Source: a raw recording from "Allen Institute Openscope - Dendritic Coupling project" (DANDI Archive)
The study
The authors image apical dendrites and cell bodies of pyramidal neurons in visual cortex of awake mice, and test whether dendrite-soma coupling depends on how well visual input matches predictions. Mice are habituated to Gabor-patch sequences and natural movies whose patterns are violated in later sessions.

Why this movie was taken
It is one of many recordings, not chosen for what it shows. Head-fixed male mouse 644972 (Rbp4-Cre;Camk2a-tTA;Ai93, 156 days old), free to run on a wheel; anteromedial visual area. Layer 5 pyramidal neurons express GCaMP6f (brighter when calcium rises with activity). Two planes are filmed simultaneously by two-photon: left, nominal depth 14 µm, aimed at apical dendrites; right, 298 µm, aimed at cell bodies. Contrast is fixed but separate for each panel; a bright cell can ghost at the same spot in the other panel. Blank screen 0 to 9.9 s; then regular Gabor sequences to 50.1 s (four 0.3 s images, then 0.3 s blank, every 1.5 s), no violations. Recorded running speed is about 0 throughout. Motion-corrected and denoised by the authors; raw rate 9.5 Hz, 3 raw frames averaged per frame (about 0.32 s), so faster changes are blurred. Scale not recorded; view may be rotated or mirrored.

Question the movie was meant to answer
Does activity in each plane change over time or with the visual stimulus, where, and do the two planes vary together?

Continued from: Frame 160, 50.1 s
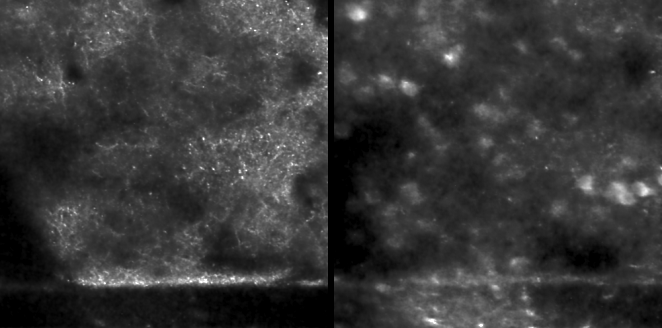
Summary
Layer 5 pyramidal neurons combine basal input near the soma with input to apical tufts below the pia, and GCaMP6f reports calcium rises linked to spiking or local dendritic entry. Individual neurons fired sparsely during the blank screen (about 2.2, 3.2 and 6.0 s), and a few were active around Gabor onset (10.1 to 11.3 s). A diagonal beaded tuft chain was active for about 3 s from 14.2 s and then recurred. The broadest joint episode came at 18.3 s, when several somata and long tuft stretches brightened, then faded over 1 to 2 s as calcium was cleared, with further somata firing to 19.2 s. A neuron beyond the shared edge band fired strongly from 21.4 to 23.6 s. Activity then passed among cells and branches, with smaller joint episodes at 28.1, 40.0, 43.8, 46.6 and 47.9 s. Members of the bright cluster each fired at times (12.9, 33.1, 40.0, 46.6 s) while neighbours held level, which argues against focus loss as the general cause.

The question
The movie answers this partly. Activity clearly changes over time in both planes, in scattered somata and short tuft segments. Soma examples are the neuron near the band at 22.1 s (dim at 17.6 s) and the soma bright at 50.1 s. The planes tend to be active in the same samples, best seen at 18.3 and 46.6 s: the correlation of active area is about 0.5, but only about 0.2 once sites active in both planes, possible ghosts, are left out. That is weak, though above chance. Each plane is also active alone: the tuft chain at 29.6 s had no somatic partner. Slow brightness changes shared by both whole panels include dark gaps, so they may be optical and are not counted. Ghosting probably explains some matches, such as the spots below the band at 22.1 and 38.8 s. No consistent response to the Gabor cycle appeared, but so few events over 27 cycles could not reveal a weak one, and no branch can be assigned to a soma.

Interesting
First, the beaded chain and a short segment roughly in line with it brighten and fade together in seven episodes (about 14 to 17, 20.8, 24, 26.8, 29.6, 35.0 and 42 s). One soma flared in the last, but it was silent in the other six. In visual cortex, almost all tuft transients also appear in the parent soma (PMC6974354), so the parent probably lies out of view; a beaded axon is another possibility. I am confident of the pairing, but not of its cause. Sparse labelling with volumetric tracing could settle parentage.

Second, tufts do not consistently clear calcium before somata. They did after the 18.3 s burst and slightly at 47.3 s, but at 38.4 s the soma fell faster, and typical large transients in both planes drop to about a fifth within 0.6 s. Elsewhere, somatic signals are slower than dendritic ones (PMC6974354), so residual firing and unproven pairs may hide or mimic a difference. Faster imaging of a traced neuron with somatic electrical recording would test this.

Third, joint episodes arise in a stationary mouse without a fixed relation to the sequence. They could reflect changing arousal or shared cortical input. Epileptiform events occur in some Ai93 crosses, but were seen in none of 11 Rbp4-Cre;Camk2a-tTA;Ai93 mice without germline recombination and in all four with it (PMC5604087), and the staggered, partial recruitment here does not resemble one field-wide event. My confidence in any cause is low. Pupil and field-potential recording over many trials would separate these.

